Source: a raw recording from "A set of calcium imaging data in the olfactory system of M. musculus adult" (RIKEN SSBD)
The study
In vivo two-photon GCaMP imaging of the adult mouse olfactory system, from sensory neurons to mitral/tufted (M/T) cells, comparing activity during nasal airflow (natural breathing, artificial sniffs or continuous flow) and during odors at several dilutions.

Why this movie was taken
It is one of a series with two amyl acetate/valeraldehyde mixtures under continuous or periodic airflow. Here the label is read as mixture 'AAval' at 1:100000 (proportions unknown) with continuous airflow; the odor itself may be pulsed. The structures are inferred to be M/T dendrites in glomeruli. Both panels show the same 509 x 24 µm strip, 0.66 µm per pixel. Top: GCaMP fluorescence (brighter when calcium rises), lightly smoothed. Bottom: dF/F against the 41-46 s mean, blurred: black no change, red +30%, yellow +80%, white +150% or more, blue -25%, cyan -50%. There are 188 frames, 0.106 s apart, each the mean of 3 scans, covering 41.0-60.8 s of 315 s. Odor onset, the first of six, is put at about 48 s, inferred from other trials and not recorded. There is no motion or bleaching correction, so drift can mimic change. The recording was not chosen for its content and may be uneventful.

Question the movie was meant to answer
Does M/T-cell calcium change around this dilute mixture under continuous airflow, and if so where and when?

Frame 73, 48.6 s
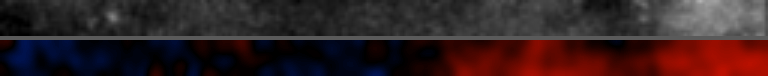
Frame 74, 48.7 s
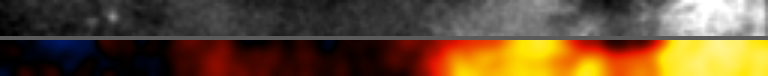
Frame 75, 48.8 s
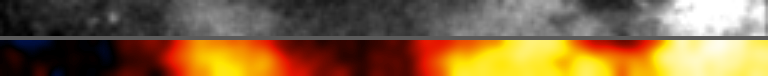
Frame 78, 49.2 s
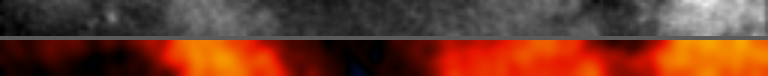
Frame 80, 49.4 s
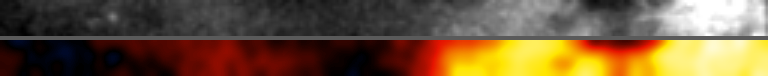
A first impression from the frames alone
Two M/T volleys 0.6 s apart under airflow labelled continuous, with no full third. Seen: three dendritic groups rise steeply from 48.6 s, fall by 49.2 s, fire again in the same order at 49.3-49.5 s, then stop except for a shoulder at the bright end at 50.0-50.2 s. No such rhythm is visible before the odor. According to my summary, the companion continuous-flow trial shows the same two volleys at the same time, and the artificial-sniff trials pulse every 0.6 s. A constant flow has no obvious clock of that period. Inference: either the delivered odor or flow was itself structured (valve transient, mislabelled mode, brief pulse), or a glomerular excitation-inhibition loop is triggered by odor onset and runs for two cycles. The match to the sniff interval would be notable if the circuit itself rings at the period it was driven at in other trials.

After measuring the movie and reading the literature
Odor under steady airflow evokes two sniff-spaced bursts
In two of two recordings labelled as steady airflow, three patches of smell-relay nerve cell dendrites in a mouse brain lit up twice about 0.6 seconds apart after odor onset, two of them much as they do for two artificial sniffs; two pulses of odor or air are the likeliest cause, but delivery was not recorded.

What cannot be tested comes first: no odor, flow or breathing record exists, and the clips hold one of six odor onsets. The doublet is seen; its cause is inferred.

After a flat baseline, two stretches of mitral/tufted neuropil rise together at about 48.6 s and a third group follows about 0.15 s later. All three fall, fire again in the same order, and decay. This holds in 3 of 3 responding patches and 2 of 2 continuous-flow files. The volleys share one spatial map (r 0.994). Averaging, smoothing, movement and repeated frames do not explain it. The far patch is clipped at its peaks, but the other two are not. A third cycle is not established.

The interval is 0.60-0.63 s in the two early patches; the artificial sniff period in the periodic files is 0.60 s. Aligned on onset, the early patches respond much as they do to the first two artificial sniffs, in 4 of 4 file pairs (r 0.954-0.997). The match falls to 0.41-0.79 when time is stretched by 20-30% either way. The continuous files show no sniff-period modulation before the odor, while the same test finds it strongly in both periodic files, so a pump left running is unlikely. The doublet starts within 0.05 s of the same time in both continuous files, which suggests locking to the odor trigger.

Several measurements do not fit a simple copy of two sniffs. The late group matches its sniff response poorly (r 0.762-0.810). It dips almost to baseline between volleys but only halfway between sniffs. Its second volley is 13-17% smaller, and its interval is longer by up to 0.05 s. Odor flushed by steady air, or inhibition, could produce the dip; neither was tested.

The likeliest reading (about 63%) is that odor or carrier air arrived as two pulses, by design or through a valve. An onset-triggered two-cycle response of the circuit remains possible (about 24%). Against that, the unclipped early patch is not weaker the second time (1.01, 1.02), and activity then collapses.

If delivery was pulsed this is ordinary: M/T cells are known to follow 2 Hz odor pulses (PMC9145232), and continuous clean flow gives no slow rhythm in the rat bulb (PMC3027679). The likely source, Iwata, Kiyonari and Imai 2017, could not be opened; its Methods or any delivery record would probably settle the question.

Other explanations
A. Circuit or receptor-level rebound after odor onset, two cycles near 1.6 Hz (about 24%). FOR: no rhythm before odor; late group weaker and later in volley 2; slow tail to about 52 s suggests odor lingers. AGAINST: no damping in mid, then collapse; coincidence with the sniff period; far/mid match to real sniffs; third cycle not established.
B. On and off responses to one odor step of about 0.6 s, or valve transient at switching (about 7%). FOR: exactly two, trigger-locked. AGAINST: same order and map (r 0.994); the late group, which shows little sniff modulation to clean air, joins both.
C. Free-running sniff pump or mislabelled mode (about 3%). AGAINST: no sniff-period modulation before or after in 2 of 2 files.
D. Breathing or movement (about 2%). AGAINST: no baseline rhythm, no shift, same time in 2 of 2 files. Breathing itself was not recorded.
E. Noise, averaging, display or splice artefact (about 1%). AGAINST: tens of baseline SDs, repeats, no duplicate frames, unclipped patches show it.

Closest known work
Nearest opened: PMC9145232: M/T cells couple to odor pulses at 2 Hz and 20 Hz, more than to constant odor. Same: M/T activity follows slow odor pulses, which would explain the doublet if delivery was pulsed. Differs: electrophysiology, known stimulus, mouse breathing. What is left as new if delivery was pulsed: little, only that three patches keep their order in both pulses. If delivery was not pulsed, the doublet itself.
PMC3027679 (opened): rats, nasal flow separated from breathing; continuous clean flow never induced a slow LFP rhythm. Same: no rhythm before odor in 25 and 27. Differs: rat LFP, clean air.
PMC6597857 (opened): single artificial inhalations at 0.25 Hz, two-photon GCaMP. No second volley in the passages read.
PMC7378796 (opened): sniff-locking in GCaMP6f; cites Iwata 2017. Continuous flow not found in the passages read.
PMC3432043 (opened): respiration-related membrane oscillations partly shaped by intrinsic currents; bears on rival A.
PMC13330860 (opened): human bulb; its abstract proposes a theta oscillation that paces odor coding without rapid sniffing; bears on rival A.
PMC10957668 (opened): no match to the terms.

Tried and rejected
Repeated frames (none). Motion (landmark within about 0.1 px). Sniff rhythm before or after odor in continuous files (none, while clear in 26 and 28). Third volley (step test does not establish it). Fixed-decay deconvolution (restart of drive at about 49.3 s; depends on assumed decay). Withdrawn after re-checking: equal peaks as evidence in far (clipped); one shared interval across 21 bins (three patches, and the late group differs); the label 'artefact', because delivery was not seen.

